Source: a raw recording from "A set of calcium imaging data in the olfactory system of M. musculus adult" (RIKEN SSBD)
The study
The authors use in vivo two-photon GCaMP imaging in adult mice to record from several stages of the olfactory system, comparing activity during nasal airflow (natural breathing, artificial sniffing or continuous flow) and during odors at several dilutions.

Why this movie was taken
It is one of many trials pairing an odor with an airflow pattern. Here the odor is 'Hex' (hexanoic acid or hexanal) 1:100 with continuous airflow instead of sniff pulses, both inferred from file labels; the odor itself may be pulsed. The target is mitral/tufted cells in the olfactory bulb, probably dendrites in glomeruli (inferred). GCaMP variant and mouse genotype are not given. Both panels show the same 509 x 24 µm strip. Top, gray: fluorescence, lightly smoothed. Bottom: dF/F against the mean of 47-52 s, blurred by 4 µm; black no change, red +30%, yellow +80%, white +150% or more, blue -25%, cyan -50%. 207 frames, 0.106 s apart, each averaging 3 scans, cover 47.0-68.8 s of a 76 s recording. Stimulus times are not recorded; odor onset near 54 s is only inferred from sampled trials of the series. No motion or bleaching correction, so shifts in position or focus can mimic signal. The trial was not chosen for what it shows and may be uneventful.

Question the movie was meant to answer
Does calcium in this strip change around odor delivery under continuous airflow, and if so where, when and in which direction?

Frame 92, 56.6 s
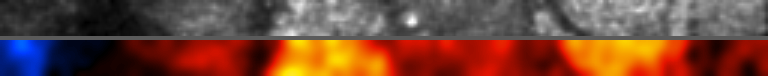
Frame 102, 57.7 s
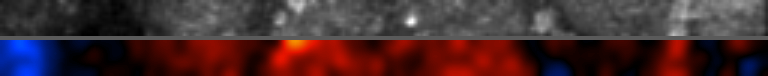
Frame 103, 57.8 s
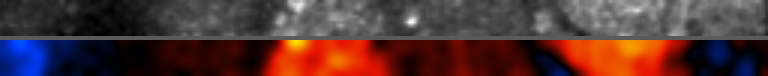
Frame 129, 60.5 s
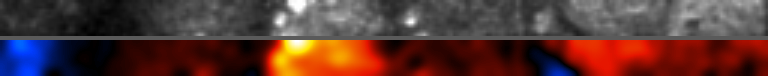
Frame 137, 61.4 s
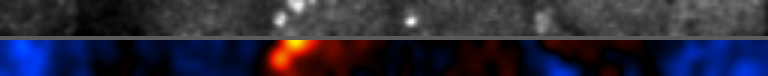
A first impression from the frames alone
Edge profiles build up over successive bursts, apparently one after the other, and outlast the odor response by seconds. Seen: in the first two bursts these profiles do not stand out from the responding neuropil. The upper one stands out around the third burst (56.6-56.9 s) and the lower one more clearly by 57.6-58.1 s. Both are among the brightest objects by 59-60.5 s, and they stay raised after the neuropil has fallen below rest (61.9-63.7 s). Inference: simple summation from slow calcium clearance could give this staircase, but facilitating input or late recruitment of particular juxtaglomerular cells could too. The earlier notes favor clearance without testing recruitment. If inhibitory, such cells could contribute to the weakening of lagging domains.

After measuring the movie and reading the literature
Slow-building, long-lasting calcium at a glomerulus edge
In one mouse's smell-processing centre, two cell-sized spots at the edge of a glomerulus brightened over successive odor bursts and stayed bright for seconds after the surrounding tissue had gone quiet, in all three trials with that odor; the upper one also seemed to miss the first burst.

What could not be tested comes first. There are no cell markers, spikes, indicator calibration, unclipped raw data or other animals, so cell type and mechanism stay open. Everything concerns two profiles in one field.

The glomerulus facing the dark gap responds in bursts about 0.6 s apart, and its neuropil falls back nearly fully each time. Two cell-sized profiles at its edge do not. In Hex_5 the lower profile's trough climbs from 0.06 to 0.42 over nine bursts while neuropil troughs stay at 0.10-0.17. At 62-64 s the profiles are 52% and 63% above rest and neuropil is 20% below it. Both do this in 3 of 3 Hex trials, whether airflow is continuous or periodic. Under ethyl hexanoate the upper does so in 3 of 3 and the lower in 0 of 3, so edge position or neuropil bleed alone does not make the staircase.

Slow clearance explains most of it: constant-drive summation with 2-4 s decay gives R2 0.92-0.97 in Hex. Is there more? For the upper profile, the rise per burst relative to neuropil grows 1.5-1.9 fold after burst 1, beyond linear and power-law summation in 6 of 6 trials. Grouped gains then level or fall, which points to late engagement rather than continuing facilitation. For the lower, growth exceeds linear summation in 2 of 3 Hex trials and power-law in 1 of 3; in Hex_5 it is not outside neuropil patches. Other measurements also weaken the claim. The step model beats the best neuropil patch in only 5 of 9 cases, and in Ehx_4 the power law fits better than the step. Late engagement is therefore likely for the upper and only suggested for the lower. The upper leads the lower by about 0.3-0.6 s in 3 of 3 Hex trials, with brightness-matched pixels.

Could processing have made this? Averaging three scans per frame acts alike on all bursts and cannot create seconds of persistence, but six frames per burst make the rise ratios noisy. Display clipping removes most upper pixels, and gamma was inverted assuming zero black level. The excerpt ends at 68.8 s, before the lower profile has fully recovered.

Untested inference: tufted somata or proximal dendrites are favoured by the inferred labelling; indicator supralinearity is the main rival to late engagement; inhibition of other domains has no support.

The record does not describe the profiles, and its paper was not found. The nearest paper opened already reports glomerular interneurons that rise throughout a stimulus and outlast it by seconds while neuropil follows it. What is left as new is small: one profile's weak first bursts, the order, and the odor difference.

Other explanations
1. Linear summation from slow clearance with equal drive from burst 1. FOR: explains most variance; not rejected for the lower profile in Hex_5. AGAINST: ratio rejected for the upper in 6 of 6 trials and the lower in 2 of 3. About 15% as the full account of both profiles.

2. Summation plus indicator supralinearity. FOR: the power law improves on linear in every responding case (dAIC -2 to -73), beats the step in Ehx_4, and is not rejected for the lower in 2 of 3 trials. AGAINST: rejected for the upper in 6 of 6, though only for this model form; indicator unknown. About 25%.

3. Progressive facilitation throughout the odor. AGAINST: grouped gains in Hex peak by bursts 2-5 and then fall (Hex_5 lower -0.12, 0.36, 0.67, 0.53). About 5%.

4. Artefact. Bleed, drift, focus and dF/F blur cannot give positive profiles over negative neuropil, nor the lower profile's odor selectivity. Under 2% for build-up and persistence. Clipping, neuropil-share error and six frames per burst could affect the early-burst claim.

5. Identity. Inferred mitral/tufted labelling favours tufted somata or thick proximal dendrites; periglomerular cells fit by size but need another label. Untested. So is inhibition of lagging domains.

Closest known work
PMC6175855 (opened passages): nearest. Glomerular neuropil followed the stimulus; glomerular interneuron signals rose continually, often peaked near stimulus end and in many instances outlasted it by several seconds; a few mitral cells also outlasted it. Same: fast neuropil, slow persistent cells. Differs: laser stimulus, interneurons, no per-burst increment test in the passages read. Left as new: weak first bursts in one profile, the order of the two, and their odor difference.

PMC8059884 (opened passages): glutamate input to mitral/tufted dendrites can facilitate, adapt or return slowly over inhalations, hexanoic acid being a facilitating example, and matches tuft calcium. Differs: whole glomeruli; here the neuropil does not build up.

PMC6397951 (opened passages): juxtaglomerular cells rise and fall monotonically to 2 s odor without resolved respiration steps. Differs: no burst-by-burst analysis.

PMC3578271 (opened passages): odor-responsive juxtaglomerular cells form a narrow shell round the glomerulus. Same location; no burst build-up in the passages read.

PMC6597857 (opened passages): inhalation-linked dynamics by cell type; interneurons follow sensory input, mitral/tufted cells vary most. Differs: inhalation-triggered averages.

PMC5890244 (opened passages): sister mitral/tufted cells differ in timing; restricted to the first sniff.

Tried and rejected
Drift and focus. Neuropil bleed as the source of the staircase. Progressive facilitation. An airflow effect: continuous and periodic Hex trials agree. Step-model AIC as proof of late engagement: withdrawn, because neuropil patches reach -37 to -78 and only 5 of 9 cases beat their own movie's best patch. Late engagement of the lower profile as established: withdrawn. Single-burst gains: too noisy. Ehx_4 grouping failed in a check (too few peaks found) and was redone; a check's output was truncated after Ehx_2, and a check supplies the missing comparisons. Not runnable: cell markers, indicator calibration, unclipped raw data, other animals.

